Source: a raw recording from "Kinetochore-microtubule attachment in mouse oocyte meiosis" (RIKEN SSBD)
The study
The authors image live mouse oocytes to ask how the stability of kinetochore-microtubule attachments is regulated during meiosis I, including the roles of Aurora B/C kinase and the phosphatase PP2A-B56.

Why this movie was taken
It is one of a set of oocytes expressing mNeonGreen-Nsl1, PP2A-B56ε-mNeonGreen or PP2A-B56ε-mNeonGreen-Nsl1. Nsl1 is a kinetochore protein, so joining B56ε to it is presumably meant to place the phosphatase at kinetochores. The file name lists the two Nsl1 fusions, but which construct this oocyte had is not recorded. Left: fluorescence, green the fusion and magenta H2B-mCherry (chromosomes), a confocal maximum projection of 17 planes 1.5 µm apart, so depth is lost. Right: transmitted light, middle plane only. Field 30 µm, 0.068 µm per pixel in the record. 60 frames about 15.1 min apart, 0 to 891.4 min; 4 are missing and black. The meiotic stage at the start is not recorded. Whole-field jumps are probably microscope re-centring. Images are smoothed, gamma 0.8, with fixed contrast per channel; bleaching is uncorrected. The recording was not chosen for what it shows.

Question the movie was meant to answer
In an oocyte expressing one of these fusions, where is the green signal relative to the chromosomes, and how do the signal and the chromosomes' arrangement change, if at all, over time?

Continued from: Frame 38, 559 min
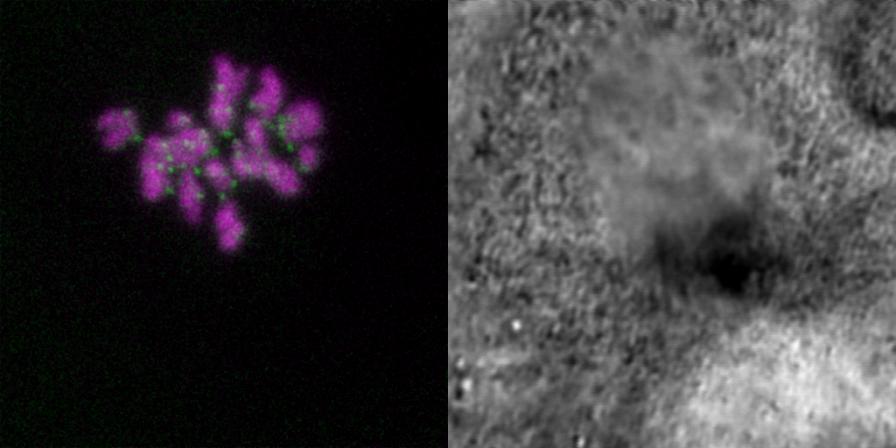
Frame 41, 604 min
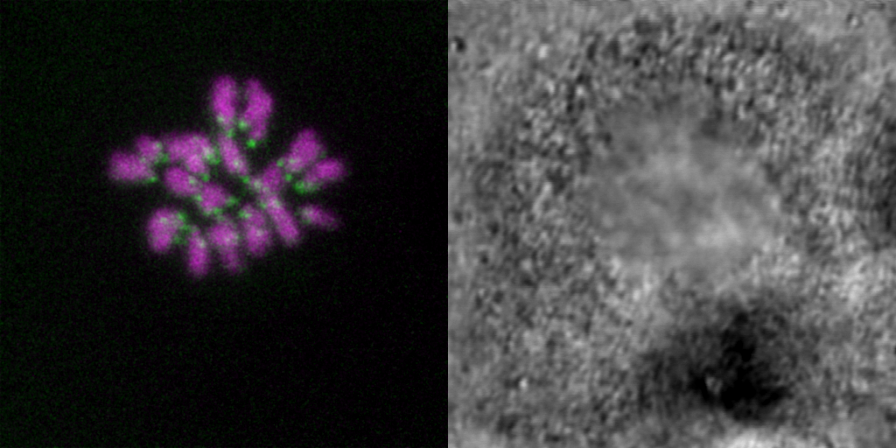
The oocyte is holding its chromosomes in a single group, now with nothing left outside it, and sorting them into a clearer radial pattern rather than compacting them. By 574 min the straggler from the midzone side and another outlying body at the group's flank have drawn into its edge. The set stays about 15.5 by 13.5 µm, while individual chromosomes shift and separate. By 604 min most peripheral arms point outward, with the fusion's foci at their inner ends, many in close pairs as expected for sister kinetochores.

The smoother zone beneath is now roundish, about 12 µm across, with many foci over it and arms reaching beyond. Microtubules probably hold the kinetochores while pushing arms outward. This fits a meiosis II prometaphase belt, or a loose metaphase plate seen end-on, which weakens the claim that alignment has failed. The foci look crisper, but a changed view could do that, and they do not report attachment stability. No sister separation is evident.

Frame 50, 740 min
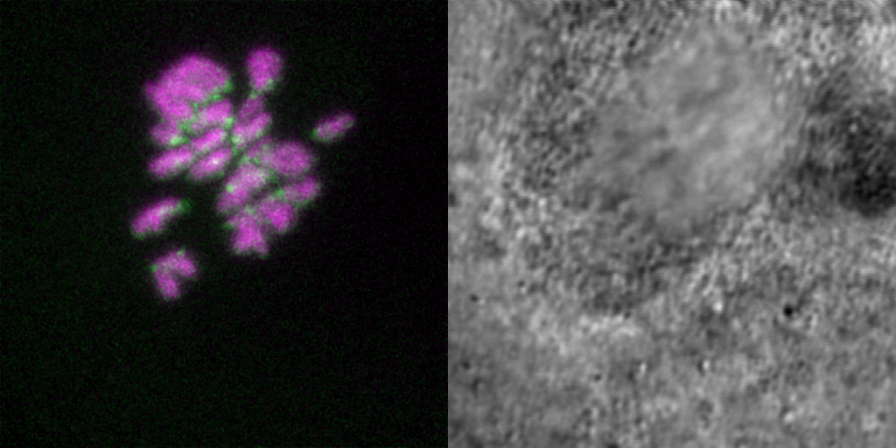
The oocyte first tidies its meiosis II chromosomes into a rosette, then probably swings the spindle from near end-on toward side view, exposing poor alignment. From 635 to 665 min the set rounds up to about 15 by 14 µm, with peripheral arms splayed outward and the fusion's foci at their inner ends. Some bodies meet end to end with foci between them, perhaps sister chromatids joined at the centromere with arms open.

At 695 min diagonal streaks, possibly spindle fibres, appear in the smoother zone. By 740 min most chromosomes form a broad, slanted band, with a dense clump at one end, and many lie roughly along the streaks' direction. Three bodies lie off its two sides, at least two with foci toward the band. That orientation argues against anaphase II and fits uncongressed chromosomes near the poles. Projection could have hidden them at 665 min, so the tidy rosette was weak evidence for alignment, though real dispersal between 695 and 740 min is also possible. Foci persist but look fainter, perhaps from depth or bleaching.

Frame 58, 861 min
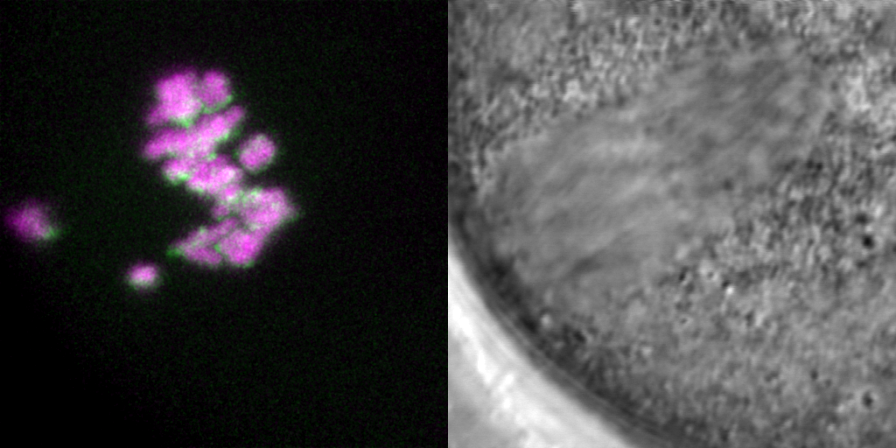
The oocyte now holds its meiosis II chromosomes on a clear bipolar spindle but does not keep them all aligned. By 755 min streaks run the length of a smooth zone with chromosomes across its middle, confirming side view; it stays about 20 to 25 µm long. One pole lies close to the cell edge by 861 min, although rotation could contribute.

The off-band bodies approach by different routes: the one on the inner side nears the band by 786 min and is no longer separate at 801 min, while the two on the cortical side adjoin it by 816 min, now with some of the fusion's foci at their poleward ends. That suggests kinetochores turning toward the nearer pole. Alignment is brief. At 831 min one body stands about 4 µm clear of the band on the cortical side, where one of those two is no longer seen, so it has probably been pulled out again. Its centre moves from about 11 to 13 µm from the band's centre by 861 min, its focus then toward the spindle, and a second body is detached nearby. Arrival from another depth remains possible.

The band remains bent, without two separating sets, so anaphase II is unlikely. Congression and loss appear to coexist, probably reflecting unbalanced attachments, but stability and any role for the fusion remain untested.

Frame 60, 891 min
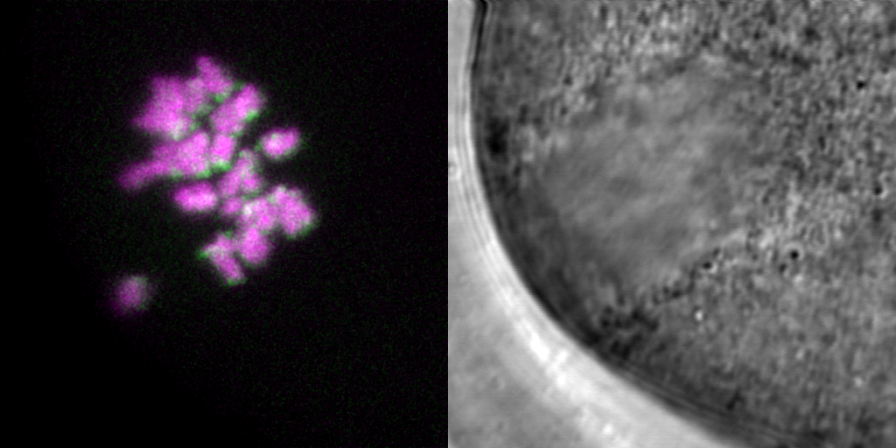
The oocyte continues to hold its meiosis II chromosomes on a spindle without aligning them all. The two cortical-side strays move in opposite directions. One, with its fusion focus facing the band, reverses its earlier retreat and closes in by about 3 µm at 876 min, then is no longer separate at 891 min. A dim arm now projects poleward from the band nearby, as expected if it joined kinetochore-first. The other retreats from the band by about 1 µm, then slightly more, dimming as it goes. Changing tilt could contribute, but whole-field drift cannot explain opposite movements, so this strengthens the case for unbalanced pulling on individual chromosomes.

The band loosens into distinct bodies, while the smooth spindle zone looks shorter and its streaks less clear, probably because the spindle is tilting. No two chromosome sets separate, consistent with the metaphase II arrest usual in unfertilised mouse oocytes. The fusion remains at kinetochores to the end, but its identity and effect on attachment stability stay unresolved.

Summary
This mouse oocyte's microtubules, unseen here, probably pull on kinetochores and push chromosome arms until homologues part and new attachments form for meiosis II. Its envelope became permeable by about 15 min and its nucleolus dissolved by 30 min. Bivalents clustered, then spread until about 121 min, many with kinetochores facing inward. From 181 to 196 min, some stretched along a shared direction between opposite kinetochores, suggesting biorientation. The set lengthened without forming a tight plate.

Homologues were separating by 302 min, about 4.5–5 h after envelope breakdown, with laggards and chromatin left in the midzone. A cleft appeared by 378 min and rounded lobes followed, probably polar body material, but abscission was never shown. Most stray chromatin then seemed to rejoin the oocyte's set, which became one group by 574 min and a rosette by 635–665 min. A meiosis II spindle was clear by 755 min. Chromosomes joined and left its bent band until 891 min, without anaphase II.

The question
The movie answers this partly. Localisation is clear: small foci of the fusion sit at chromosome tips and edges from 45 min (166 min shows this well) and persist to 891 min, as expected for kinetochores. They fade to about half their contrast or less during anaphase I, when the fusion forms a bright midzone patch about 5 by 3 µm (317–393 min; 347 min), then recover on chromosomes from 378 min. The arrangement goes from cluster to spread belt, stretched bivalents, disorderly anaphase I, rosette and an imperfectly aligned meiosis II band. Projection and rotation limit judgements of alignment. The unrecorded construct and lack of an identified control prevent attributing any behaviour to the fusion, and attachment stability was not measured.

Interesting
First, anaphase I began early without a visible tight plate. Of three other oocytes in the set, one did the same at about 4.5 h; the other two formed plates, one dividing at about 6.5 h and one not within 13 h. The two early oocytes had dim nuclear foci before envelope breakdown, relative to their own prometaphase foci, while the other two had bright ones. The pairs might be the two constructs, but that is a guess from four cells. Prematurely stabilised attachments, or a checkpoint silenced directly, could explain early onset. Identify the constructs, then compare with uninjected oocytes, scoring Mad2 and cold-stable microtubules.

Second, the fusion gathered at the midzone as kinetochore foci faded, then dwindled to a streak by 468 min. It also gathered between separating sets in both other oocytes that divided, as a compact spot about 2 µm across in the later one. A midzone structure is therefore likely, but it does not reveal B56ε: B56 can bind KIF4A (PMC12357305), while Prc1, which oocyte kinetochores bind, also accumulates there (PMC7253481). Co-image PRC1 and tubulin with each construct, and photoconvert kinetochore fusion to test transfer.

Third, chromatin left in the division plane mostly seemed to re-enter the oocyte, and meiosis II chromosomes later strayed individually. About 20 bodies can be separated at 650–665 min, close to the 20 expected if most homologues segregated, but overlap could hide a few gained or lost. Track chromosomes in 3D with labelled microtubules, then count kinetochores in monastrol-treated eggs.

